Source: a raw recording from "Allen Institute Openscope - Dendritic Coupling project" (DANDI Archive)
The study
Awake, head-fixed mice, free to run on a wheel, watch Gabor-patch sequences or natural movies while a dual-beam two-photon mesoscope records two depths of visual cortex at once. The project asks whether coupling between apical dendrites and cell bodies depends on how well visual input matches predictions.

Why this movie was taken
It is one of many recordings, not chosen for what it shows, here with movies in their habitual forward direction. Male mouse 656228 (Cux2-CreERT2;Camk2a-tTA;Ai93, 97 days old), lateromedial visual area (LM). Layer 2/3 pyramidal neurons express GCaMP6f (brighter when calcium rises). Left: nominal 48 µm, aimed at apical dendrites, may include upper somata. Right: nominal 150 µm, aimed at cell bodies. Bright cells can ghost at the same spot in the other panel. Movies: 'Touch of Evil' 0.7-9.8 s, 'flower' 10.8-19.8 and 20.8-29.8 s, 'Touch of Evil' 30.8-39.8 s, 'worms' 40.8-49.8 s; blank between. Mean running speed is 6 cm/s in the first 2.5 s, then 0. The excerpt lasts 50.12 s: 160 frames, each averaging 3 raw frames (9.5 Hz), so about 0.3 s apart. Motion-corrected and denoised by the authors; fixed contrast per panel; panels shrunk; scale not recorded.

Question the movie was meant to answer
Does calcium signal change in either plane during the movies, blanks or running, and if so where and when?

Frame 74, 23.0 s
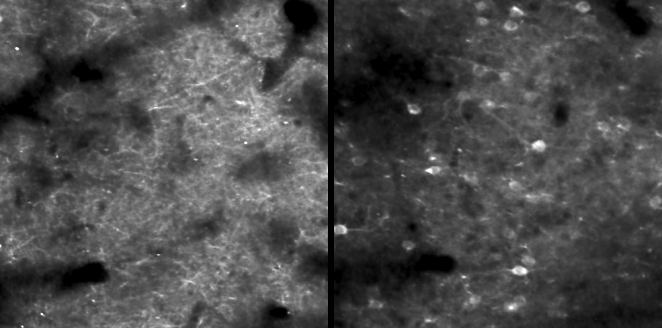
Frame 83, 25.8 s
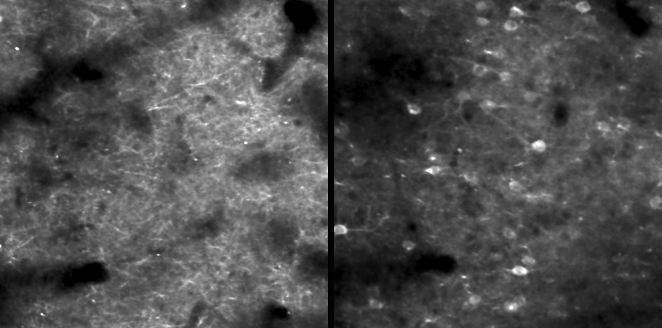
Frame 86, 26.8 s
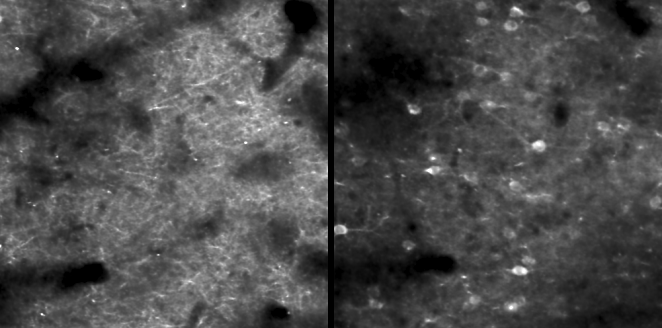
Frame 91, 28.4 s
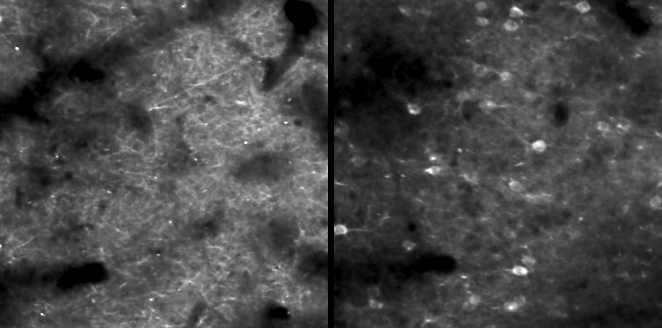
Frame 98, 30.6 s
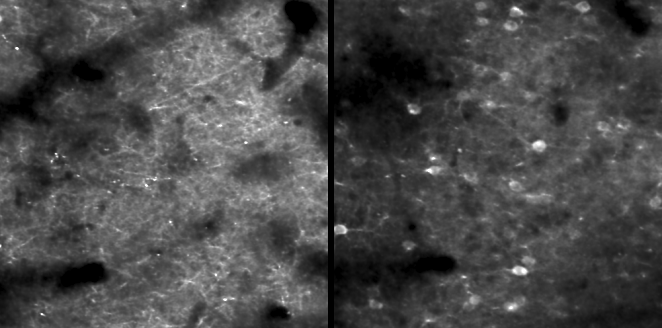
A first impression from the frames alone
A late-clip dendrite pair follows the 'flower' title, while the early sequence does not. Seen: the pair peaks at 19.5 s and 29.6 s, about 8.7-8.8 s into both clips listed as flower. It is not bright at 9.8 s or 40.0 s, late in both Touch of Evil clips, or at 50.1 s, just after worms. At 19.9 s, 0.4 s after its peak, it looks much as it does at 0.0 s. Inference: clips start about every 10 s, so if the schedule extended backwards, the 0.0 s event would be the tail of one near -0.5 s, at the same late phase of an unseen clip. The clip from 20.8 s would then carry an early sequence matching Touch of Evil and a late event matching flower. That weakens the simple mislabelling explanation in the notes and suggests that early and late responses follow different variables. Few repeats and the weaker 29.6 s event limit confidence.

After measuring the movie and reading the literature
Dendrite events are real; movie labels are doubtful
A small group of shallow dendrites in mouse visual cortex really did light up near the end of two clips listed as 'flower', but that link is not trustworthy, because in three of four recordings brain activity repeats between clips with different listed titles as readily as between clips with the same title.

The observation holds. In the shallow plane, a segment beside the upper vessel, one along its flank and a third in the corner brighten together (r = 0.91-0.92). Each of the three has three clear peaks: at the opening frame, 19.5 s and 29.6 s, 8 to 26 times the noise. They are silent at the ends of the other three clips. The opening signal is already decaying, so its peak is unseen. The segments are sharp and stationary and their surroundings do not change with them. They may belong to one neuron; no soma was identified.

The meaning attached to 'flower' is not supported, though the deciding test, reading the stimulus table, could not be run. Six of 22 active deep regions fire in order in clips listed Touch of Evil, flower and Touch of Evil, not in the other flower clip. Early similarity, without the pair's corner, is 0.66-0.75 among those three clips; between the flower clips it is 0.06. Across this and two other recordings, strong early repeats occur in 2 of 6 same-title clip pairs and 6 of 24 different-title pairs. In the fourth they occur in 4 of 4 and 0 of 6, so the method recognises fitting labels. Off-schedule similarity in the three never exceeds 0.19, and the Gabor control gives 0 of 10 above its null.

One variable could suffice. The pair fires about four seconds before the deep sequence at both seen peaks, plausibly before the opening one, and never before the two clips lacking it. If movies truly began near listed phase seven seconds, pair and sequence would share one movie. The best boundary is 6.75 s (deep plane p = 0.01) against 0.5 s in the control. This came out mixed: other late activity in this movie does not predict the next clip, late clips two and three do not otherwise match, and the boundary test fails in the sister session. A supposed match of the sequence across sessions is withdrawn, because the Gabor movie scored nearly as well.

Averaging three frames or denoising could blur events but not make them recur ten seconds apart. Excerpting cut off the first event, and mapping frames to stimulus times, by the authors or when this clip was made, could itself have produced the mismatch. That cause is untested.

Running confounds the first event only. Separate early and late variables are not excluded but rest on three events. Brief events at fixed movie moments are known (PMC8397750). The result is a caution, for these three excerpts only: check stimulus times against the raw file before analysing by title.

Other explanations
1. Wrong titles, correct boundaries. Explains the early sequence; leaves the pair irregular or tied to shared content. About 25%.
2. First reader's view: titles right, early and late events follow different variables. For: pair in 2 of 2 'flower' clips, 0 of 2 'Touch of Evil', 0 of 1 'worms'; one deep region fires at +3.8 s in both flower clips only. In rec_15984916 clip 3 also matches clip 1 late (0.88) but clip 5 early (0.64), the kind of split this view predicts, though a time shift predicts it too. Against: other late segments fire at +8.3 s in ToE2 and worms but not ToE1, and with the pair's corner removed the flower clips share no late activity above the 99% null. About 10%.
3. Anticipation: late firing foretells the next clip. For: pair pattern over clip ends (1,0,1,1,0) equals the sequence's in the next clips; chance 1 in 10 for a random three of five. Against: three events, post hoc, and the rest of the late population does not predict. About 3%.
4. Running or arousal. The mouse ran at 0-2.5 s, when other dendrites also lit up, so event one is confounded; the other two occurred at 0 cm/s. About 5%.
5. Coincidence of two spontaneous events. About 7%; two phase-matched events cannot exclude it.
6. Motion, ghosting or display artefact. Below 1%.

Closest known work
Nearest: PMC8397750 (opened by passages): mouse V1 layer 2/3 cells answer a repeated 30 s 'Touch of Evil' clip with brief episodes fixed in time but variable in gain. Same: sparse, phase-locked events of varying size. Different: V1 cells, one movie, no apical dendrites or title comparison. Left as new: only that an LM shallow dendrite group shows such events; an ordinary extension.
PMC10619982 (opened by passages): visual neurons have several movie-fields in a silent movie, including in immobile mice. Different: no apical dendrites.
PMC10860604 (opened by keyword): somata versus distal apical dendrites with pattern violations; different question.
PMC10192216 (abstract): related dataset of somata and apical dendrites over days.
PMC6974354 (abstract): widespread correlated tuft events in V1 layer 5, consistent with segments acting together.
No paper found on a stimulus mismatch in this dataset (one search).

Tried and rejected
- Same deep sequence in other sessions: withdrawn as support. rec_15984916 peaks at 0.38 (p = 0.008), but 500 null rolls reach 0.39, so the earlier null maximum of 0.30 (60 rolls) was too low; the Gabor movie, which should lack it, also gives 0.34 (p = 0.01).
- Late similarity predicts next clip: r = 0.82 in main with all pixels, -0.12 without the pair's corner. Not independent support.
- A common offset: best phases 6.75, 6.5 (not significant), 0.5 and 1.75 s; none claimed. Main's shallow plane alone without the corner gives 7.0 s, p = 0.14. Clock drift or frames trimmed in denoising cannot be tested here.
- Pair's soma: only a diffuse patch.
- Recurrence runs: contaminated by shared quiet states.
- rec_15984676 comes from a running mouse; running was not regressed out.
- In the control, deep-plane late activity shows no repeats at all (0 of 4 same-title), so the late test has little power there.

